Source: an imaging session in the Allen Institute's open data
# When the drinking stops: a motor cortex neuron that burst again after its job was done

A mouse was given one neuron in its motor cortex with which to earn water. Whenever that cell brightened, a spout moved toward the mouth. Many mice learn to exploit such a cell within minutes. This one did no better than the cell's resting activity would have done unaided.

The chosen cell often burst again seconds after the reward, around the time the mouse stopped drinking, and sometimes kept going for half a minute. Its neighbours divided each reward into approach, drinking and aftermath, and two of them timed their activity to the last lick. After a success, half of the cells stirred at the start of the next trial. After a failure they barely responded.

## The circuit and the task

The cells lay 125 µm below the surface of primary motor cortex, at the top of layer 2/3. Excitatory neurons in this layer combine input from sensory cortex, thalamus and one another, and feed the deeper neurons that project to the brainstem and spinal cord. In this five-month-old male they carried the slow calcium indicator GCaMP6s. Twenty-four cells picked by the experimenter were imaged about 19 times a second, for nearly four minutes of rest and then 20 minutes of task. Activity is given as ΔF/F, the rise in fluorescence relative to baseline. A value of 1 is a doubling, and a cell above that level is called active here.

One cell, the conditioned neuron, controlled a motorised water port. Each trial began with the port withdrawing and a tone sounding. Fluorescence above a threshold then advanced the port in steps of about 0.7 mm. Nine steps within ten seconds made a hit, and a lick released the water. After a hit, the next trial waited until the neuron had gone quiet. After a miss, it followed in 1.5 s.

The mouse scored 35 hits in 92 completed trials. Its training history is not recorded, but it knew what the port was for, collecting water a median of 0.11 s after the port arrived. It sat head-fixed in a tube, so there was no running to measure.

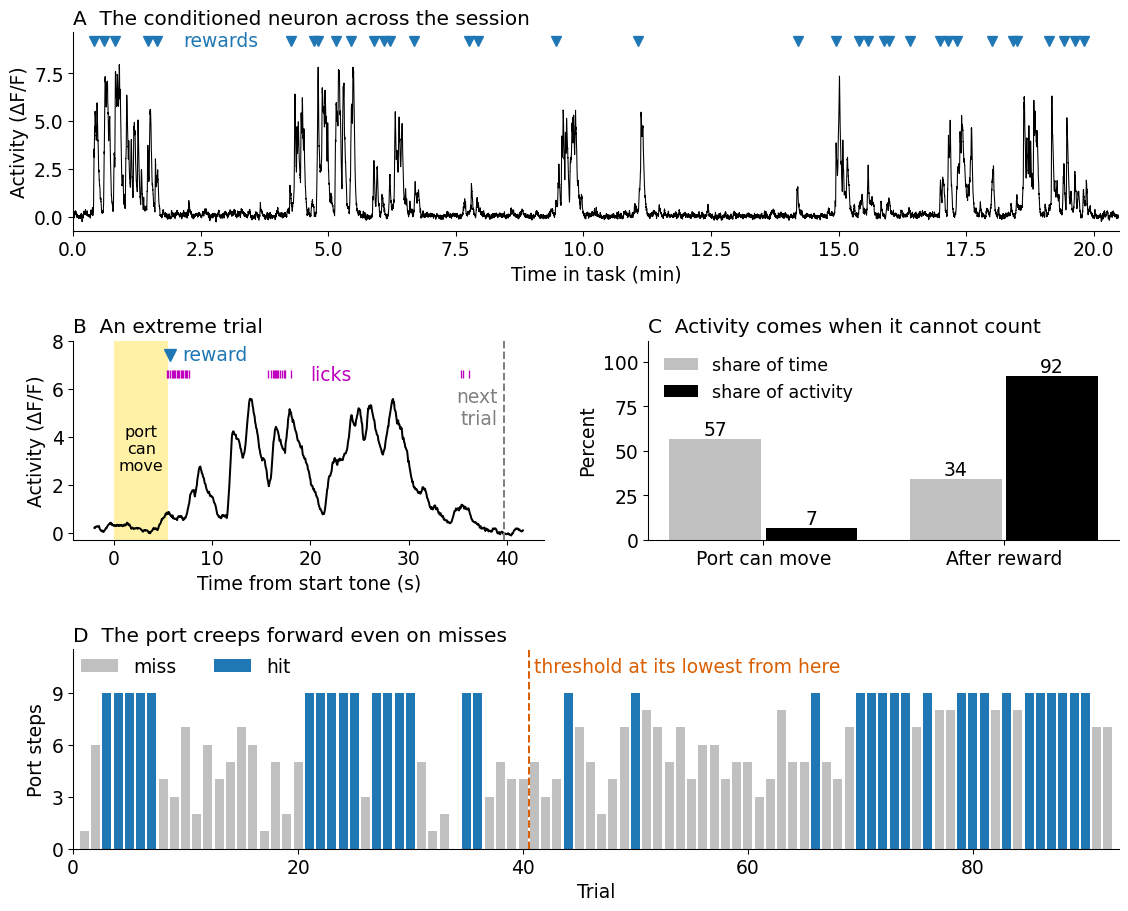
## 1. The conditioned neuron peaked again after it had been paid

The periods in which the neuron could move the port filled 57% of the session but held only 7% of its activity above baseline. The periods between a reward and the next trial filled 34% and held 92% (panels A to C).

Most of that imbalance follows from the rules, because the start of a long burst wins the trial and the remainder is then counted as coming after reward. Applying the same rules to the cell's resting activity put 87–91% of it after the imaginary rewards. The imbalance alone is therefore no evidence of a reward signal.

The shape of the activity says more. On average it had two similar peaks, one 0.4 s after reward and another at 3.4 s, with a dip in between while the mouse drank. The second peak coincided with the end of licking, at a median of 3.2 s. On 23 of 35 hits the largest post-reward peak came more than two seconds after the water, against about a third of the few imaginary hits at rest. A fading indicator cannot produce a new rise, so the cell must have been driven again.

This was costly. The wait from reward to the next tone ranged from 4 to 37 s and exceeded 15 s ten times. Waiting beyond the minimum used up 4.6 of the 20 minutes. Daie and colleagues (2026, bioRxiv preprint), who describe this task, also found that lingering activity delays the next trial.

In the task, the long bursts probably accompanied a movement. Large shifts of the brain in depth occurred in 40% of motion measurements during strong bursts, against 2% when the cell was quiet. One guess is grooming or a change of posture after drinking, but no video was available to check. At rest the cell produced a 40 s train of bursts with neither water nor such shifts.

## 2. Success recovered without the neuron getting stronger

The mouse hit on 14 of the first 31 trials, 4 of the next 31 and 17 of the last 30 (panel D). The final stretch looks like learning, but the neuron's activity in the second before reward fell from a median of 2.2 in the first third to 0.95 in the last, partly because a lowered threshold let weaker activity win. The median time to reward doubled from 1.7 to 3.4 s. The cell was active for 22% of the task and 19% of the rest period. Its resting activity, played through the task's rules, would have won 41–47% of trials, a rough estimate from about 17 imaginary ones. The mouse won 38%.

On misses the neuron never reached the active level, yet the port advanced a median of five of the nine steps. The threshold lay so close to baseline that flicker in single images crossed it. In a simulation that closely matched the real steps on misses (correlation 0.92), averaging the signal over a second cut the advance from 5.1 steps to 0.2.

The threshold was adjusted four times and was at its lowest from trial 41. That lower setting doubled the simulated advance on the same late misses, from 2.9 to 5.8 steps. Flicker supplied about one of the nine steps on earlier hits and about three on later ones. The lower threshold is not the whole explanation, since it yielded only two hits in its first 25 trials. Success returned along with the neuron's bursts, as the creep on misses grew from five steps to seven.

Across many sessions, Daie and colleagues found that hit rate and the conditioned neuron's activity both rise within 40 trials. This session departs from that average. A port that creeps forward regardless may tell the brain little about which activity moved it, but their mice learned with a threshold set just as low, at the cell's median resting fluorescence. A late improvement in the timing of bursts cannot be excluded.

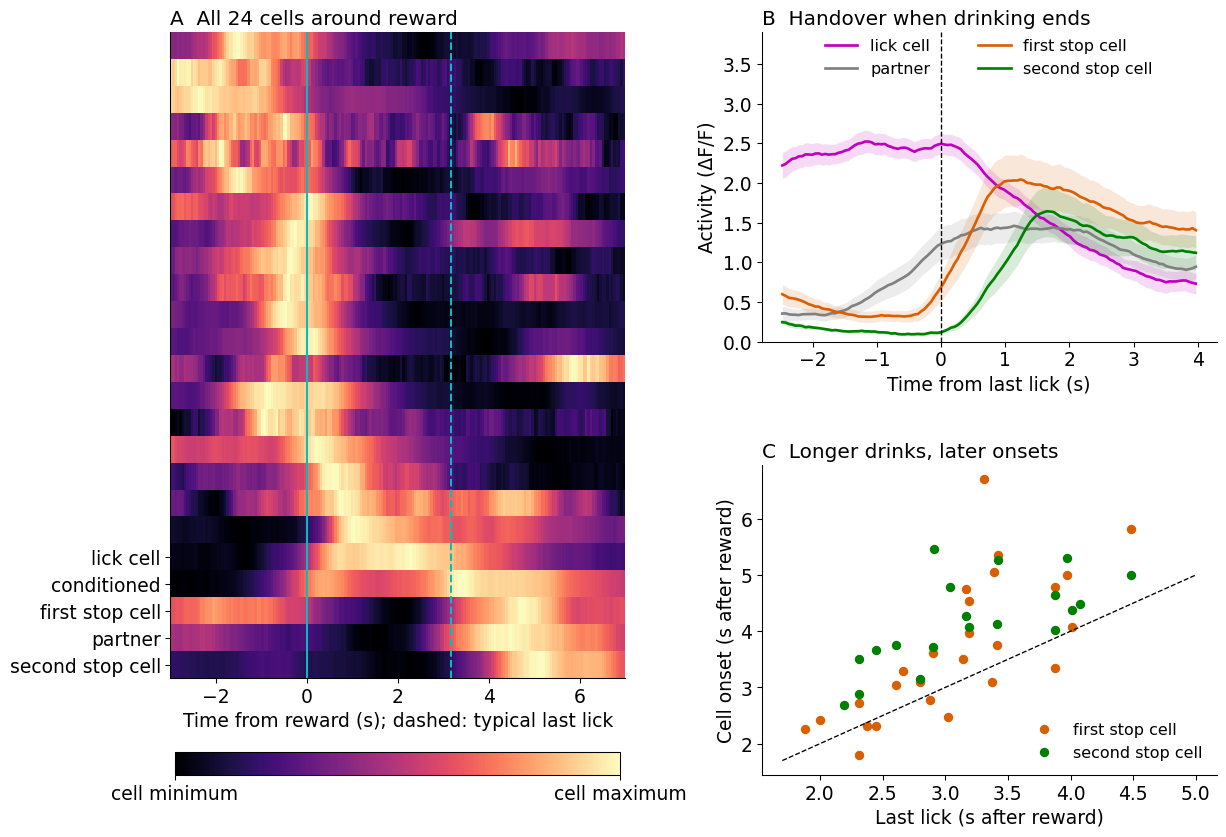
## 3. The population divided each reward into three acts

The cells became active in a repeatable order around reward. Panel A sorts them using half of the hits and shows their activity on the other half. Across random halves, peak times agreed with a correlation of 0.73, whereas randomly chosen moments rarely gave more than 0.38.

The first act was the approach. Ten of the 24 cells, including the conditioned neuron, rose more than chance would allow in the last second before reward. The burst that won the water was thus part of a wider local event, which could reflect the mouse's own movement, its sensing of the advancing port or, on the 16 hits won within two seconds, the start of the trial.

The second act was drinking, at about seven licks a second, and it belonged to few cells. Three climbed further, while nine fell from their approach levels. The strongest of the three, called the lick cell here, was active on 34 of 35 rewards and followed lick rate with a correlation of 0.81.

The third act began as licking ended. The lick cell faded, and seven cells rose, again including the conditioned neuron.

The smallest changes may be light from surrounding tissue. Subtracting the glow seen in nearly silent cells left six cells rising on approach, five falling during drinking and six rising afterwards.

The likeliest mechanism is that each cell receives input related to a different part of the behaviour, so the order of the cells mirrors the order of the actions. The fall during drinking could be local inhibition or just withdrawal of excitation. Calcium signals cannot separate these, and they do not show that one group triggers the next.

## 4. Two cells marked the end of a drink

Late activity could be a delayed response to water, or it could be tied to stopping. The drinks varied in length from 1.9 to 5.5 s, which allows the two to be told apart (panels B and C above).

Two stop cells stayed low during drinking and then switched on. The first responded on 26 of 35 rewards, with a clear rise a median of 0.4 s after the last lick. The second responded on 19, at 0.8 s. When the mouse drank for longer, both waited longer: their onsets followed the time of the last lick with rank correlations of 0.84 and 0.74. A fixed delay from reward would not do that.

A third cell rose earlier, a median of 0.3 s before the last lick, and followed the length of the drink more loosely (0.45). Because it was the cell most closely correlated with the conditioned neuron, it is called the partner. The conditioned neuron's second rise had similarly loose timing, a median of 0.2 s before the last lick. The end of a drink therefore typically unfolded over about a second, starting with the partner and conditioned neuron and finishing with the two stop cells.

Cerebellar Purkinje cells are known to ramp up before licking bouts end (Gaffield and colleagues, 2022, eLife). The two stop cells here come mostly too late to be commanding the stop, although the first began climbing before the last lick in 10 of 26 responses. More probably they report the stop, or belong to whatever the mouse does next. Both were also active at other times.

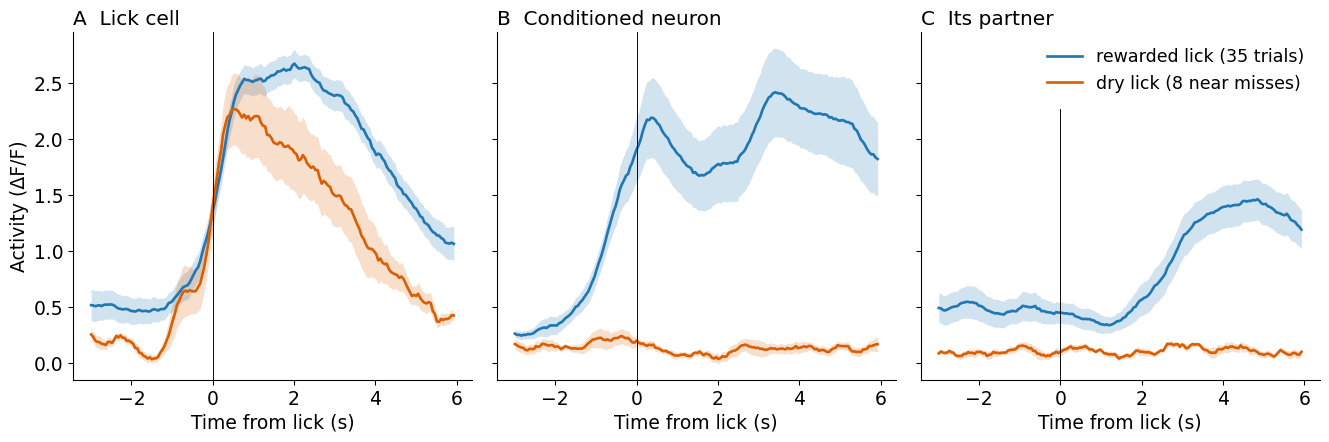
## 5. Dry licks recruited the lick cell but little of the aftermath

The creeping port provided a natural experiment. On eight misses it came within one or two steps of the goal, and the mouse touched it with its tongue but got no water.

The lick cell responded just as strongly at first, averaging 2.1 in the second after either a dry or a rewarded lick. On misses where the port stayed at least three steps short, it averaged only 0.1 at the end of the trial. It therefore signals reaching for the port with the tongue, or the port's closeness, and does not need water.

The conditioned neuron and its partner behaved quite differently. Three to six seconds after a rewarded lick they averaged 2.2 and 1.3. After a dry lick both stayed near 0.1. The second stop cell also stayed quiet, while the first responded on three of the eight.

Selection is a concern, because a trial is a miss precisely when the conditioned neuron is quiet. But on the 12 hits won with only weak activity, below the active level, the neuron still went on to average 1.5 in that later window, well above the dry trials (p = 0.003). Three very large responses contributed much of this, and three of the 12 hits had essentially none.

Something about a completed drink thus favours the late activity. Dry attempts involved only one to four contacts and the port soon withdrew, so swallowing, prolonged licking and a wet face are all candidates, as is reward itself. Lee and colleagues (2022, eLife) found that motor cortex pyramidal cells respond to novel rewards and habituate over days. Here the conditioned neuron's late activity fell from 3.2 to 1.4 between the session's first and last thirds, while the partner's held steady.

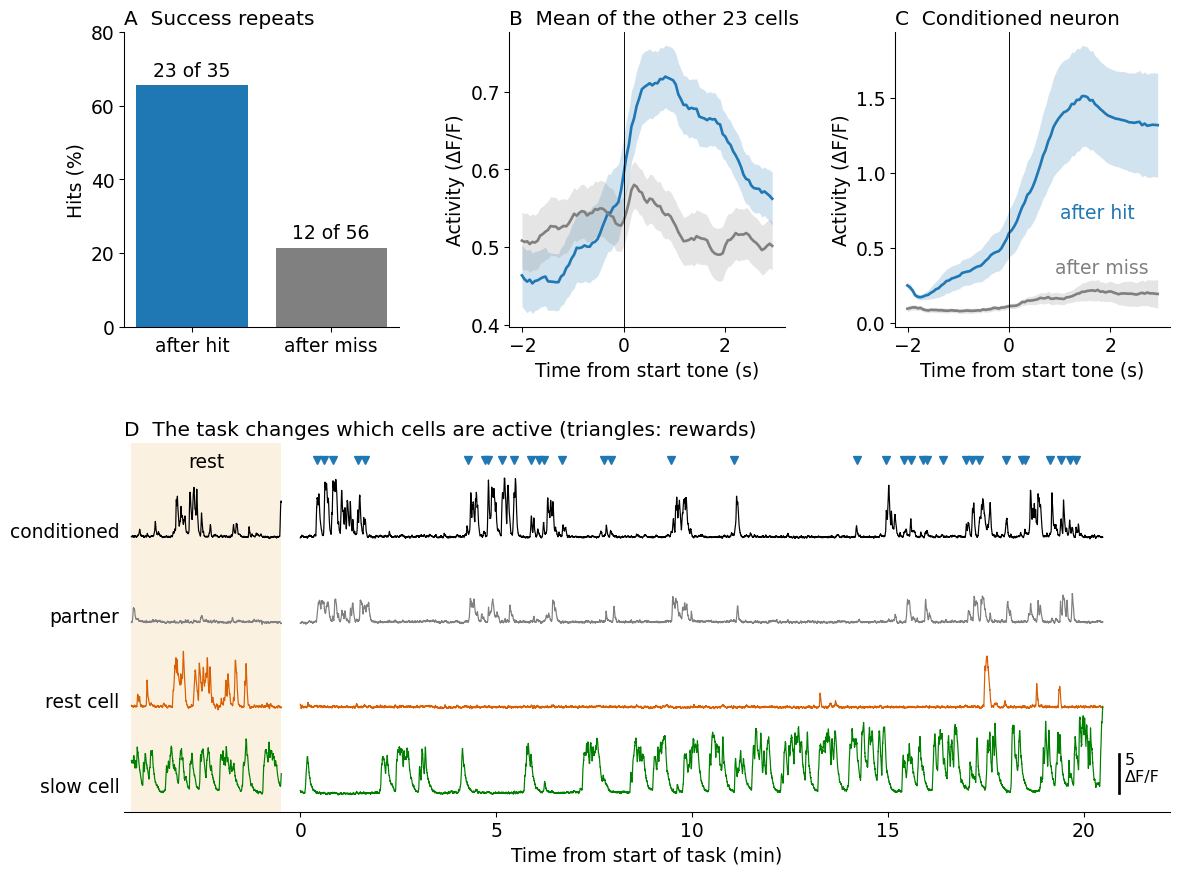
## 6. The start of a trial roused the circuit mainly after a success

Hits came in streaks. A hit followed 66% of hits but only 21% of misses (panel A), and there were unbroken runs of 13 and 15 misses. Hits that followed a hit were also faster, at a median of 1.8 s against 5.7 s.

The circuit's response differed in the same way. After a hit, 12 of 24 cells rose reliably in the second or so following the tone. After a miss, none did. The 23 cells that had no control over the port rose by 0.19 on average after hits and 0.01 after misses, with only a brief flicker in the second case (panel B).

Several things argue against reading this as a memory that sets up the next success. The rise began before the tone, most clearly in the conditioned neuron (panel C), and waiting for that cell to go quiet selects a lull from which activity can rebound. Among trials that went on to fail, the difference shrank to 0.11 against 0.03 and was not reliable. The streaks themselves were no longer clearly above chance when trials were compared only within blocks of ten (p = 0.09). Finally, on held-out trials, activity before the tone identified the previous outcome well (0.85, where 0.5 is chance and 1 is perfect) but predicted the coming one poorly (0.60, within chance).

The streaks may reflect a slow state of engagement, lasting a minute or two. Mice are known to alternate between engaged and disengaged states, in step with arousal and movement (Hulsey and colleagues, 2024, Cell Reports). Such a state does not readily explain the rise, which depended on the last outcome and not detectably on the surrounding hit rate.

A plainer guess is that a trial's start was a bigger event after a hit, when the port left the mouth after an unpredictable pause. Withdrawal from nearly as close, after misses of seven or eight steps, produced no average rise, but the population was then already as active as at its peak after hits.

## 7. The task changed which cells were active, and with whom

Although the conditioned neuron was about equally busy at rest and in the task, its surroundings changed. Ten cells more than doubled their active time and seven more than halved it. About half as many differed that much between a typical four minutes of task and the remainder, so some of this is ordinary fluctuation. Three cells stand out (panel D).

The partner was nearly silent at rest and unrelated to the conditioned neuron (correlation −0.05), but closely related to it in the task (0.56). During strong bursts of the conditioned neuron, it averaged 0.1 at rest, mostly from one long train, and 1.3 in the task. Their coupling therefore appears conditional. A shared input that arrives after drinking is a more economical explanation than a new connection, since the two were active together from the first few rewards.

A rest cell was active for 34% of the rest period and only 1.5% of the task. It was silent for the first 13 minutes of trials. It had not drifted out of view, because it later produced a burst of 6.7, close to its resting maximum of 7.3. The task may have removed its drive or placed it under sustained inhibition.

A slow cell was active in plateaus lasting a median of 23 s and up to 64 s. It dropped during drinking and tended to oppose the conditioned neuron (correlation −0.33). It was active for about three quarters of the rest period, a quarter of the first seven minutes of the task and three quarters of the last seven. It might track quiet sitting or growing satiety, although it stayed busy during the late run of hits. Its signal took over twice as long to fade as the conditioned neuron's, so slow calcium clearance probably lengthens its plateaus.

## How far this goes

These are 24 hand-picked cells in one mouse on one day, so the fractions do not describe layer 2/3 as a whole. Timing is secure: the port's control pulses followed the conditioned neuron, and no other cell, at a stable delay of roughly a tenth of a second.

The signals were not cleaned of brain motion or of light from surrounding tissue. Motion, measured about once a second, and slow drift accounted for a median of 9% of each cell's variance, and 28% of the conditioned neuron's. Removing them left most reward profiles almost unchanged and preserved three quarters of that neuron's post-reward excess. The background glow changed by only about 0.05 around task events, far too little to explain the named cells. The typical pair of cells was almost uncorrelated (0.03), and no two traces looked like the same cell.

The main unknown is what the body was doing. The cells distinguished approaching, drinking and having finished, and the neuron chosen to drive the port was at least as involved in the last of these as in the first.

